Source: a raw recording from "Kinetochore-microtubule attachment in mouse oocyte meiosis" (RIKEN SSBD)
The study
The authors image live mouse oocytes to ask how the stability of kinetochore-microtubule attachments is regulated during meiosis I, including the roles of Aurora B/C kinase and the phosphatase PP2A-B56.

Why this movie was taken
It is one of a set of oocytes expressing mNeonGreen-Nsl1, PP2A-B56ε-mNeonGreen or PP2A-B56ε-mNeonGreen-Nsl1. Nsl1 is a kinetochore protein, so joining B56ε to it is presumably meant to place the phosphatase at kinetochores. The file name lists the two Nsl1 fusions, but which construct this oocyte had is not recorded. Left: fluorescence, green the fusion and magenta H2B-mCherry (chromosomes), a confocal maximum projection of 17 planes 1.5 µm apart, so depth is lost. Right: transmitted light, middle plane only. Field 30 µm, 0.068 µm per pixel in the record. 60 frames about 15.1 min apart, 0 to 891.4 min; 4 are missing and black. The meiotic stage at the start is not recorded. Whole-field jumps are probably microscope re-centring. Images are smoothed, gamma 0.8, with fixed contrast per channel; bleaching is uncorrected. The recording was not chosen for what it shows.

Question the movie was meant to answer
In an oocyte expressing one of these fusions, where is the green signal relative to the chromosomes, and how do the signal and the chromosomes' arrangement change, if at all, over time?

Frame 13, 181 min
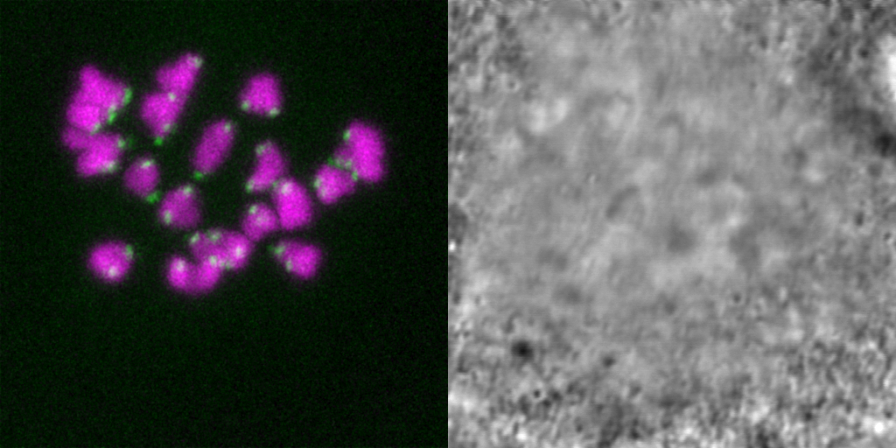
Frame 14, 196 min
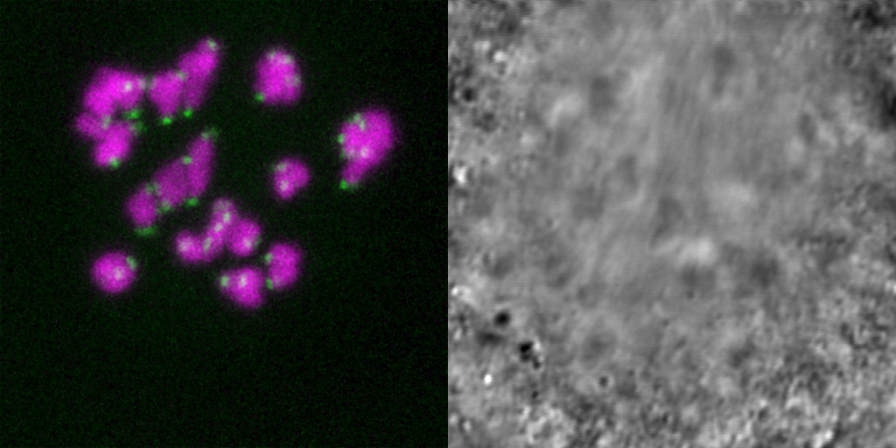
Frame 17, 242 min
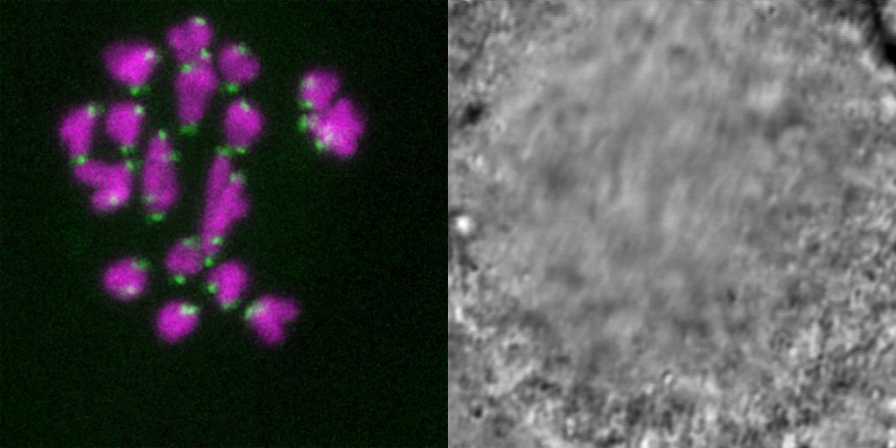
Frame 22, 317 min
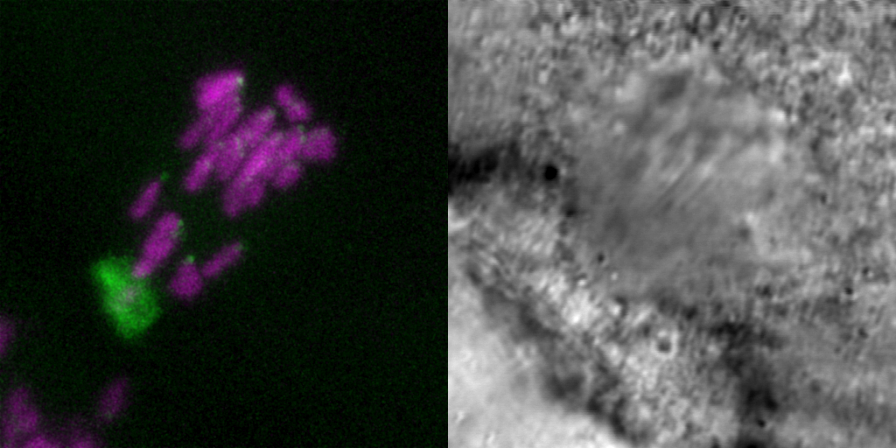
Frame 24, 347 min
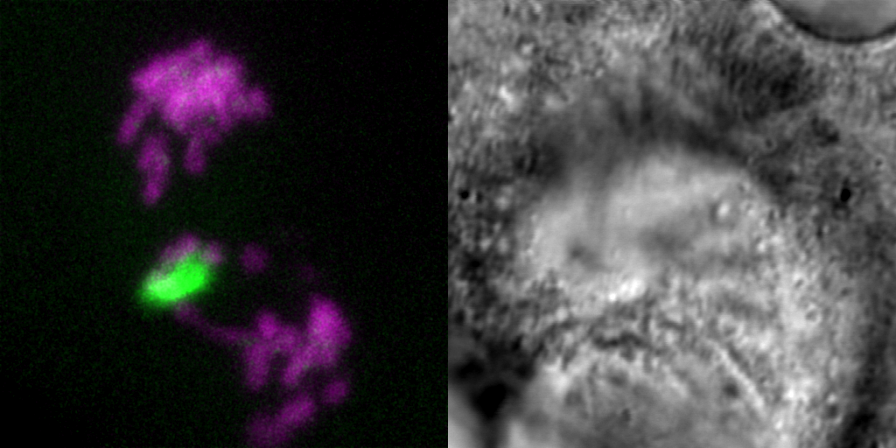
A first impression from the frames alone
Anaphase I starts straight from a scattered, elongated array, with some bivalents still keeping both kinetochores on one side. Seen: at 272 min (frame 19) the central bivalents are stretched in parallel. At least one large outlying body beside them still has all its visible fusion foci on the side facing the set, and a curved body lies beyond the array. No tight plate is seen, yet by 302 min (frame 21) two sets are parting. Established: mouse oocytes usually congress before anaphase, and mono-oriented kinetochores should keep some checkpoint signal, although the oocyte checkpoint tolerates a few. Inference: the division was triggered without alignment, by premature attachment stabilisation or by direct checkpoint silencing through kinetochore phosphatase. The construct is unrecorded, so the cause is open. One of three sister oocytes behaved the same way, so this may be a repeatable class.

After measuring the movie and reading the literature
Egg cell divides early without lining up chromosomes
In two of four mouse egg cells making a tagged protein, the first meiotic division began about two hours earlier than in a third cell and while the chromosomes were still scattered along the spindle; why this happened was not tested.

A mouse oocyte normally gathers its twenty bivalents at the spindle equator before homologues separate. Two of the four oocytes here did not. The cause cannot be tested: the construct is unrecorded, and there is no checkpoint reporter, drug challenge, uninjected control or z-stack.

In the main oocyte the nuclear envelope broke down between 15 and 30 min. By 272-287 min the central bivalents were stretched in parallel, with others spread around them, and at 302 min two sets were parting. Chromatin spread along the bivalent axis at 287 min was 4.80 um, with 42% of its area more than 4 um from the middle. The smallest spread in any direction was about 4.1 um at every threshold. The same measure recognises a plate: 2.5 um in L3 just before it divided, 1.9-2.3 um in L4. At 287 min those two were at 3.5 and 3.4 um.

L25 repeats the pattern, scattered at 257 min and splitting by 272-287 min, with laggards. L3 divided from a plate at about 438 min; L4 held a plate and did not divide by 891 min. From envelope breakdown the early pair took 4.0-4.8 h and L3 6.3-7.1 h.

Some measurements weaken the reading. The main array was narrowing, from 6.14 to 4.80 um over the last hour, so congression was incomplete rather than absent. The axis estimate has low coherence, although its direction was steady. And the mono-orientation claim fails its own last frame: the outlying body had its foci on one side at 257-272 min, but by 287 min they were about 2.4 um apart along the array axis, and the other two outliers look like bent bivalents. Maximum projection could conceal how outliers lie in depth. It is unlikely to have produced the scatter, because the sets parted in the image plane close to the measured axis.

What is seen, then, is early anaphase from an unaligned set in 2 of 4 oocytes. I infer weak or early-lost checkpoint signalling; an intact checkpoint satisfied by unaligned but attached bivalents remains a serious rival. Weak fusion signal in the immature nucleus of the early pair hints at two construct or dose groups, but contrast was set per movie.

The phenomenon is known in kind. Human cells locked in the phosphatase-bound BUBR1 state divide without alignment (PMC10577578), and Zwint-1-depleted mouse oocytes divide early, misaligned and with laggards (PMC4614028). Only the phosphatase-fusion cause in oocytes would be new, and the unread Figure S5E may already address it.

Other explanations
Proximate causes:
1. An intact checkpoint satisfied early, by premature or hyperstable attachment of unaligned bivalents (about 25%). For: foci on one side at 257-272 min; little change in the smallest-axis spread from 242 to 272 min. Against: bodies moved and reoriented between 272 and 287 min.
2. Ordinary variability with tolerance of non-aligned bivalents (about 12%). For: tolerance of a few is established, and uninjected oocytes are missing. Against: nearly half of the chromatin area was >4 um off the middle, in main, and scatter recurred in L25.
3. Projection hides a tilted plate (about 6%). Central bivalents lie stretched in the image plane and the sets part close to that axis within 15 min, so a plate should be seen edge-on. Depth is lost, so individual outliers cannot be placed.
4. Segmentation, drift or spliced frames (<2%): checks in a check.
Ultimate cause, alternative to phosphatase: injection, phototoxicity or dominant-negative overexpression of an Nsl1 fusion (about 30%). For: construct unknown. Against: discrete foci and stretching bivalents suggest working kinetochores.

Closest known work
Nearest: PMC10577578 (opened). Human cells with BUBR1 locked to B56gamma have a weak checkpoint and hyperstable attachments; all divide without chromosome alignment, with anaphase defects in most. Same: unaligned division. Differs: mitosis, a defined construct, and prometaphase lengthened rather than shortened.
PMC4614028 (opened): Zwint-1 knockdown in mouse oocytes gives early polar bodies (6 h 58 min vs 8 h 5 min), misalignment and laggards, with loss of Mad2. Same: early, misaligned, lagging meiosis I. Differs: knockdown, about one hour of acceleration.
PMC7253481 (opened): Ndc80-deleted oocytes enter aberrant anaphase with checkpoint defects; no stable bipolar spindle.
PMC3898714 (opened): weak checkpoint response to a few misaligned chromosomes.
PMC7072534 (opened): review; more PP2A-B56 alters the timing of attachment stabilisation, and BubR1-borne PP2A-B56 seems not required for checkpoint silencing in oocytes.
PMC3220673 (abstract only; the opened text gave no matching passage): argues for a robust oocyte checkpoint.
Left as new: only the possibility that a kinetochore fusion in this set causes it in oocytes, which is untested.

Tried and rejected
Tilted-plate reading: axis-specific and axis-free spread do not support it, but depth is lost. Threshold sensitivity: negligible. Mono-orientation kept into anaphase: not established, because at 287 min the foci of the outlying bodies are separated roughly along the array axis. Green mass after anaphase as a construct marker: rejected, since L3 also shows it at frames 31-34. Spot area in the immature nucleus: separates the pairs but is confounded by per-movie contrast and dose. Eggs' chromosomes were not counted reliably, so aneuploidy is not claimed. Correction to my first draft: 'most of the set' off a plate was too strong; the figure is 42% of chromatin area >4 um from the middle.

